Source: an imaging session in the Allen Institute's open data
# When the gratings stop getting through: inhibitory neurons in the visual cortex of one mouse

In the last quarter of an hour of this session, inhibitory neurons in a mouse's visual cortex repeatedly stopped responding to the screen. Strong moving stripes kept coming every three seconds, yet for up to three and a half minutes at a time, some five hundred cells all but ignored them. The cells did not fall silent. They shifted towards the pattern they adopt in front of an empty grey screen. When the mouse stirred, the responses often came back for a few seconds.

That empty-screen pattern is the second surprise. For most of these neurons, in the resting mouse, it is the more active one. Strong gratings suppressed about three cells for every one they excited, and which cells were excited depended sharply on how fast the stripes moved.

## The circuit and the experiment

Inhibitory neurons in the cortex inhibit each other as well as the excitatory cells around them. Parvalbumin (PV) cells supply fast inhibition near the cell body, and somatostatin (SST) cells act on dendrites. VIP cells and SST cells inhibit one another. Two further families, Lamp5 and Sncg, are concentrated near the surface. In other work, gratings excited PV and SST cells, had mixed effects on VIP and Lamp5 cells, and suppressed Sncg cells (Bugeon et al. 2022, PMC9279161).

Here a five-month-old female mouse expressed the calcium indicator jGCaMP8s across inhibitory types. Eight planes in primary visual cortex, 400 µm wide and 40 to 320 µm deep, were imaged about 11 times a second for 63 minutes. They held 514 cell bodies once duplicates and unreliable signals were set aside. Activity is given as ΔF/F, the fractional change in a cell's fluorescence, and a response is the change from just before a grating. No cell's molecular type is known, so every assignment to a family below is a guess.

The mouse was head-fixed on a wheel and had no task. Gratings drifted in one of eight directions for 2 s, separated by 1 s of grey. One 14-minute block varied contrast from 5% to 80% at a drift rate of one cycle per second (1 Hz). The next varied drift rate from 1 to 15 Hz at 80% contrast. Six minutes of grey followed, and then both blocks were repeated. The logged grating times were 20 s early and have been realigned, and the order of the conditions was inferred with help from the responses. No pupil or eyelid measurements were available.

## 1. Strong gratings turn most inhibitory cells down

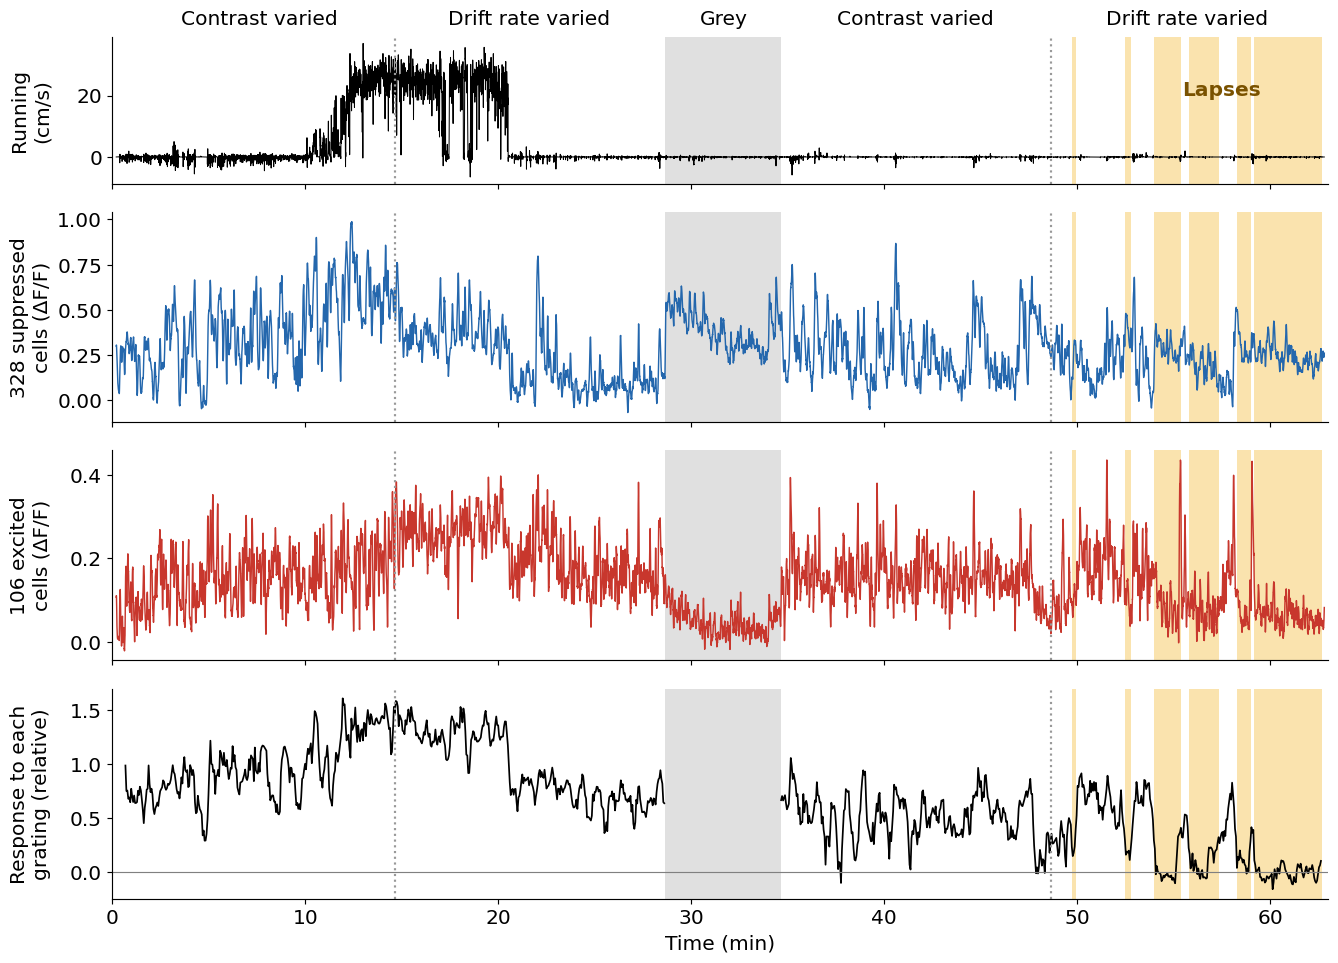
The figure shows the whole hour: running, the two main groups of cells, and the strength of the population's response to the gratings, where 1 is the average for the first half hour.

In that first half hour, 80% gratings, mostly drifting at 2 Hz or faster, suppressed 328 cells (64%) and excited 106 (21%). The average changes were −0.10 and +0.14 ΔF/F. These labels divide a continuum, but they were stable: over 90% of each group kept its sign on later trials outside the lapses. Suppressed cells were the majority in every plane except the deepest. The dips belong to the cells themselves. They appeared in 322 cells with no correction for the glow of surrounding tissue, and in 304 with all of it subtracted. Bugeon and colleagues, whose gratings lasted only half a second, found mainly excitation instead.

When the gratings gave way to grey, the suppressed cells rose within about three seconds, from an average of 0.10 to about 0.5 ΔF/F. They then sagged to 0.30 by the fifth minute. Of these cells, 95% were more active on grey than during the preceding gratings, when the mouse was at rest. Earlier, running had held them near their grey-screen level even during gratings. The excited cells went almost quiet on grey.

One possible mechanism is that the excited minority inhibits the rest, as SST cells are known to inhibit VIP cells. However, trials that drove the excited cells harder did not bring deeper suppression. The two groups instead fluctuated together (correlation +0.38, but only about +0.1 with all surrounding glow subtracted). Shared arousal could hide an antagonism, but the majority may also be losing excitation. In a cortex stabilised by inhibition, extra drive to inhibitory cells can lower their overall firing by quieting the excitatory neurons that feed them (Sanzeni et al. 2020, PMC7324160).

## 2. Late in the hour, the visual response switches off and on

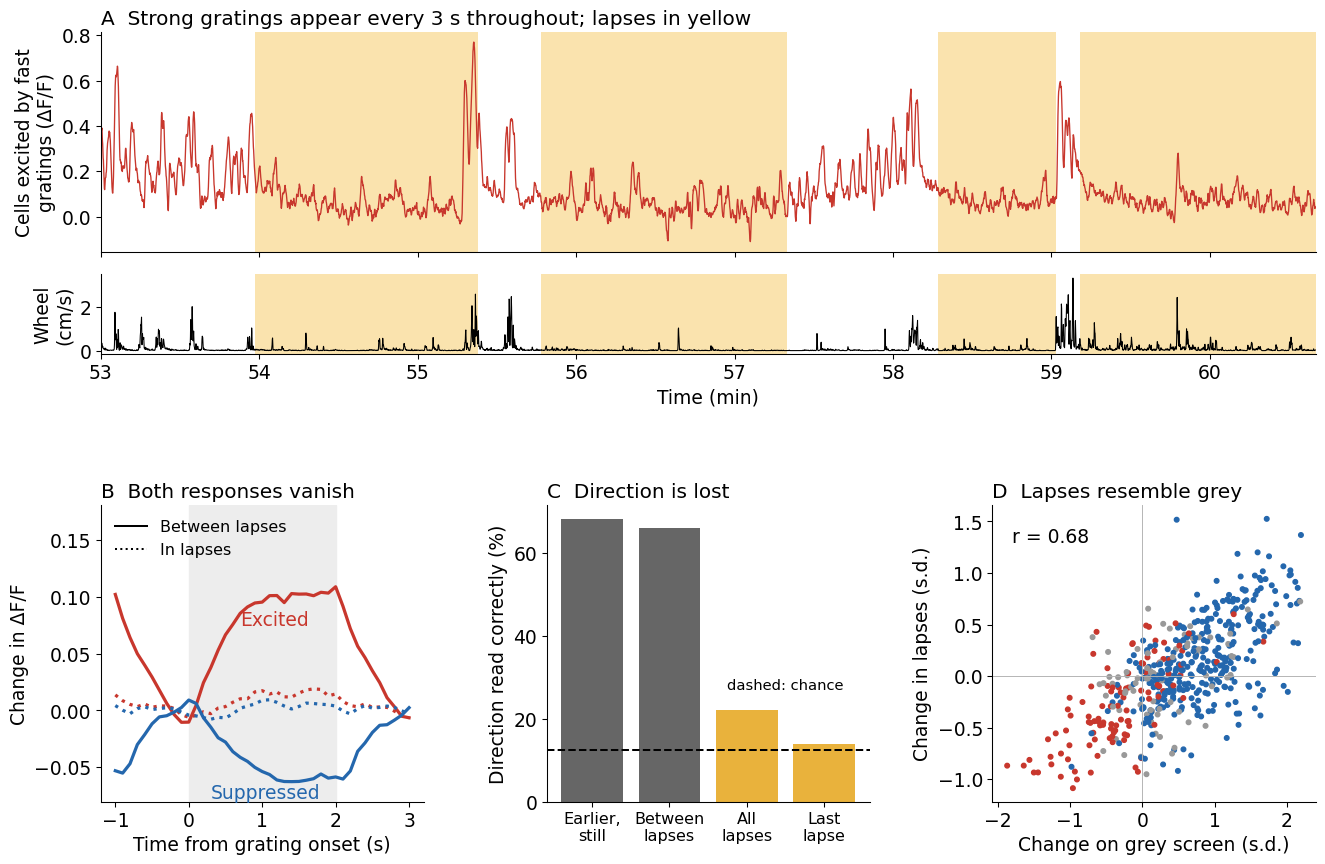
The final block contained six lapses, stretches of at least four trials in which the smoothed population response fell below 30% of its early average. They lasted 12 to 210 s and covered 152 of the block's 271 gratings (56%), although their exact number and borders depend on the cut-off. The same stimuli had produced no lapses half an hour earlier. Shorter dropouts had begun in the preceding contrast block.

The lapses were identified from half of the cells, and the other half confirmed them. In those cells the response during lapses was 6% of its earlier size in the stationary mouse. Between lapses it was 83%. Of these 252 cells, 125 responded reliably between lapses and none did within them. Excitation and suppression disappeared together (panel B), and all eight depths lost at least 90% of their response.

Information about the stimulus went too (panel C). The cells' activity identified the direction of motion on 68% of earlier stationary trials and on 66% of trials between lapses. Within lapses this fell to 22%, still above the chance level of 12.5%. During the last and longest lapse it was 14%, indistinguishable from guessing.

Gradual habituation cannot explain a response that returns almost intact, sometimes from one grating to the next. Fading or lost focus cannot either, since the cells were no dimmer during lapses than between them. Because responses of both signs vanished at every depth, the interruption probably lay upstream of these neurons.

## 3. During a lapse, the circuit moves towards its empty-screen pattern

Cells that had risen on the grey screen tended to rise during lapses, and cells that had fallen tended to fall (panel D, correlation 0.68). The pattern was unlike the effect of running (−0.12). The shift was only about 40% as large as the one on grey, so the match is in shape more than in size.

The web of correlations between pairs of cells switched as well. During lapses it resembled the grey-screen web (similarity 0.83) more than the web seen during gratings (0.58). Between lapses the order reversed, to 0.58 and 0.85.

Movement often accompanied the return of the response (panel A). On the 16 final-block trials when the mouse shifted the wheel, the response was about three times that on the other trials. The cells identified the direction on nine of the 16, where chance would give two. Similar movements on the grey screen did not activate the excited cells. These bursts were therefore visual responses, and their link to the mouse's behaviour makes a faulty display unlikely. However, one 93 s lapse ended gradually with the wheel still, and the last one persisted through several twitches.

My best guess is that the mouse's eye was closing or otherwise covered, and cleared when she stirred. The main alternative is sleep, with the thalamus no longer passing the signal on. Head-fixed mice often do fall asleep during imaging, with their eyes open (Turner et al. 2020, PMC7758068). Deep sleep should make cells fluctuate in unison, though, and that did not happen. The average correlation between cells was 0.11 in lapses, close to the 0.09 on grey. This only weakly favours a block at the eye, since not all sleep is synchronised and the mouse's state on grey is also unknown. In either case, a stationary wheel concealed two very different conditions of the cortex.

## 4. Drift rate changes which inhibitory cells are recruited

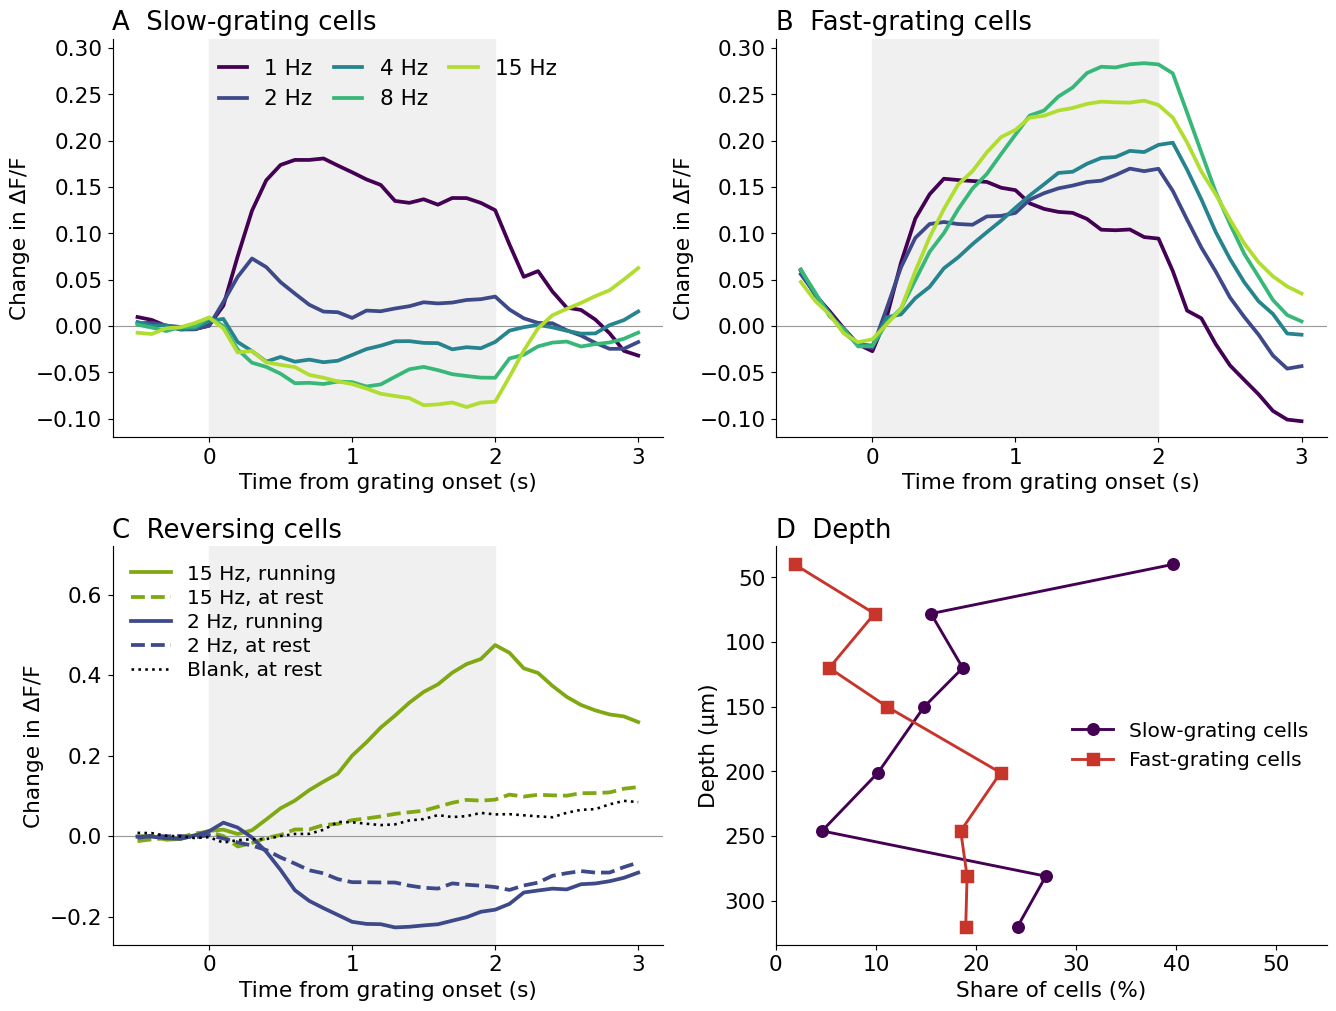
Suppression dominated most clearly when the stripes moved quickly. In the first drift-rate block, 1 Hz gratings excited 139 cells and suppressed 93. At 4 Hz, with the same contrast, they excited 49 and suppressed 304. The balance at 1 Hz depended on context, however. Mixed in with fainter gratings, the identical stimulus suppressed more cells than it excited, by about 260 to 75 in the second contrast block. Three response patterns stood out, with a little overlap.

One hundred cells were excited by slow gratings but not by fast ones (panel A). At 1 Hz they reached half their peak in about 0.2 s. Doubling the rate to 2 Hz cut their mean response from 0.14 to 0.03 ΔF/F, leaving little more than a blip at onset. At 8 to 15 Hz, about half were suppressed. Between lapses in the final block, 98% again preferred slow to fast. They occurred at all depths but were commonest at 40 µm, in layer 1, where they made up 20 of 52 cells (panel D).

Sixty-eight cells were excited at 8 to 15 Hz (panel B), and most of these also responded to slow gratings. They made up 19% of the cells below 200 µm and 7% of those above, and only one lay in the top plane. With fast gratings they took about 0.6 s to reach half their peak and kept climbing for nearly the full 2 s. The same group rose in 0.2 s at 1 Hz, so the slow climb is not a limit of the indicator.

Up to 35 cells were suppressed at 2 to 4 Hz but rose at 15 Hz (panel C). By the end of a 2 Hz grating they were down by 0.16 ΔF/F. Their rise at 15 Hz came mainly during running, when it reached 0.41. At rest it was 0.08, little more than the 0.05 they gained when a grating was skipped. In the resting mouse, then, they may simply escape suppression at the highest rate. In the final block 83% were again higher at 15 Hz, against 28% of the other suppressed cells.

The fast-grating cells are plausible SST cells. SST cells respond well to large gratings (Bugeon et al. 2022), and the excitatory synapses onto them strengthen during sustained firing (PMC10630508), which could produce the ramp. Their inhibition might then cut short the slow-grating cells, which in layer 1 are probably of the Lamp5 family. None of these connections was tested here.

## 5. Faint gratings produce one apparent response and one real one

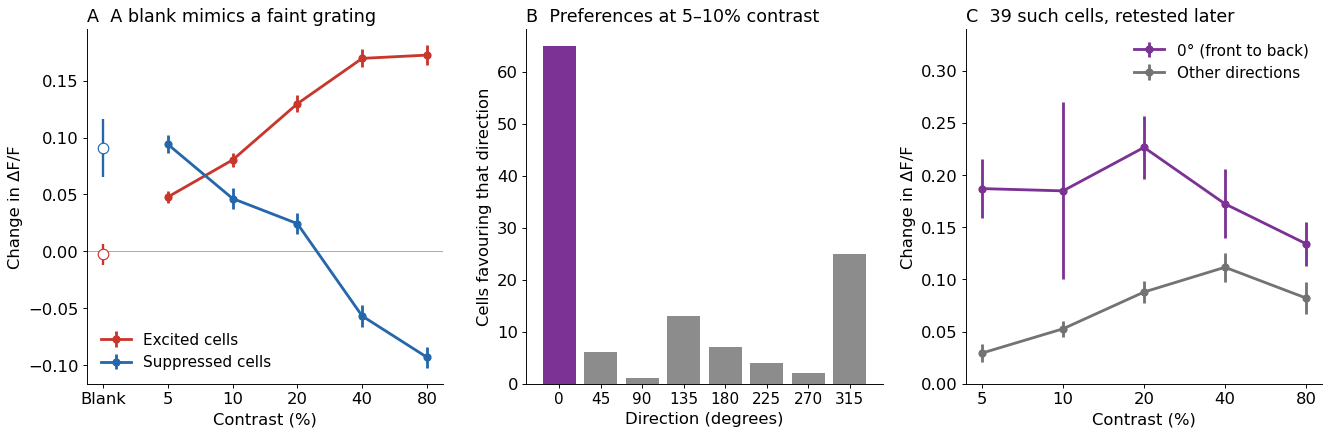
The suppressed cells seemed to like faint gratings. They rose by 0.09 ΔF/F at 5% contrast and fell by the same amount at 80% (panel A). But they also rose by 0.09 on the 13 comparable trials when no grating appeared. On average, then, their apparent preference is probably recovery from the previous grating: one second of grey is too short for them to get back to their resting level. Indeed, the rise was 0.13 after a strong grating and 0.05 after a faint one. The excited cells did detect 5% contrast, rising by 0.05 against zero on blanks, and they levelled off at 40%.

A smaller set of cells had a real and specific sensitivity to faint motion. At 5% to 10% contrast, 65 cells favoured a single direction, most likely front to back (panel B). No other direction drew more than 25, and shuffled trials rarely gave any direction more than eight. At high contrast this lead disappeared, with 35 cells favouring front to back and 52 the opposite direction.

The preference lasted. Of 39 such cells picked from the first contrast block, about two thirds again ranked that direction first in the second, when the mouse did not run. The group gave 0.19 ΔF/F to faint motion in that direction and 0.04 to the others (panel C). In their direction, a 5% grating worked at least as well as an 80% one.

VIP cells are known to favour faint front-to-back motion, the flow that forward movement creates, and to be suppressed by high contrast (Millman et al. 2020, PMC7591255). Only six of the 39 cells here fit that whole description, while 27 belonged to the group excited by strong gratings. The bias may therefore extend beyond VIP cells, perhaps inherited from upper-layer excitatory neurons, which showed it weakly in the same study. Eye movements that follow the stripes could also contribute.

## 6. Running boosts the two groups in different ways

The mouse ran once, for about nine minutes at roughly 23 cm/s. Compared with the same stimuli at rest, running raised the activity of 43% of cells by more than half a standard deviation and lowered it in 7%. Between 120 and 200 µm deep, 53% of cells rose. In the top and bottom planes only about a fifth did, and in the top plane about as many fell.

In the excited cells, running tripled the grating response in the drift-rate block, from 0.07 to 0.20 ΔF/F, and left the level between gratings unchanged. In the contrast block the gain was smaller, about 1.6-fold. In the suppressed cells, running more than doubled the level between gratings, from 0.20 to 0.47, while the dip deepened only from 0.09 to 0.13. Running thus mainly amplified vision in one group and added background activity to the other. Suppressed cells still outnumbered excited ones during running, by 258 to 152, compared with more than five to one at rest.

A single bout is easily confused with slow drift. However, the cells that fell when it ended had largely risen when it began (correlation 0.75). Seventy-three later fidgets, typically moving the wheel 1.4 cm, also raised 308 cells and lowered 41, with effects lasting several seconds. Their pattern partly matched that of running (0.44), although the 13 fidgets on the grey screen had little average effect.

Arousal signals such as acetylcholine could supply the background drive, while stronger visual input from excitatory neighbours could supply the amplification. Both groups gained, which agrees with earlier evidence that running during visual stimulation does not simply turn one inhibitory class on and another off (Dipoppa et al. 2018, PMC5946730).

## 7. Almost no cell is indifferent, and activity is dense

Before the lapses, only six of the 514 cells showed neither an overall response nor any difference between gratings. Several may simply have been too dim to measure, and cells that never lit up could have been missed altogether. The response depended on direction in 70% of cells, but tuning was broad and mostly to orientation. The median excited cell gave about half its best response to stripes at right angles, and about 90% to the opposite motion.

On the grey screen, 35% of cells were clearly above their noise level at any moment. During strong gratings the share was 17% in the rest just before, 24% in later blocks, and 35% during running. The median suppressed cell was active for 47% of the grey period, and the median excited cell for 1%.

Distinct calcium transients occurred about five times a minute in the typical cell. They were about 1.3 s wide and 0.6 ΔF/F high, and probably reflect many spikes each. Gratings raised their rate in excited cells from 2.0 to 6.7 a minute. In suppressed cells the rate hardly changed, from 5.5 to 5.1, but 72% now peaked within half a second of a grating's onset, as rebounds from the grey gap. Gratings thus chopped a sustained level, most likely steady firing, into brief recoveries. Broad tuning and steady activity are both expected of cells that pool input from many neighbours.

## What this session suggests

In this mouse, the upper cortex had a busy inhibitory resting state. Strong, fast patterns shifted the activity to a smaller and, on average, deeper set of cells. The resting state began to return whenever visual drive was withdrawn, whether by a skipped grating, a grey screen or a lapse. Calcium in cell bodies does not say how much inhibition the excitatory neurons received, and the smaller set may well deliver more. It does suggest that seeing changed which cells were supplying that inhibition.

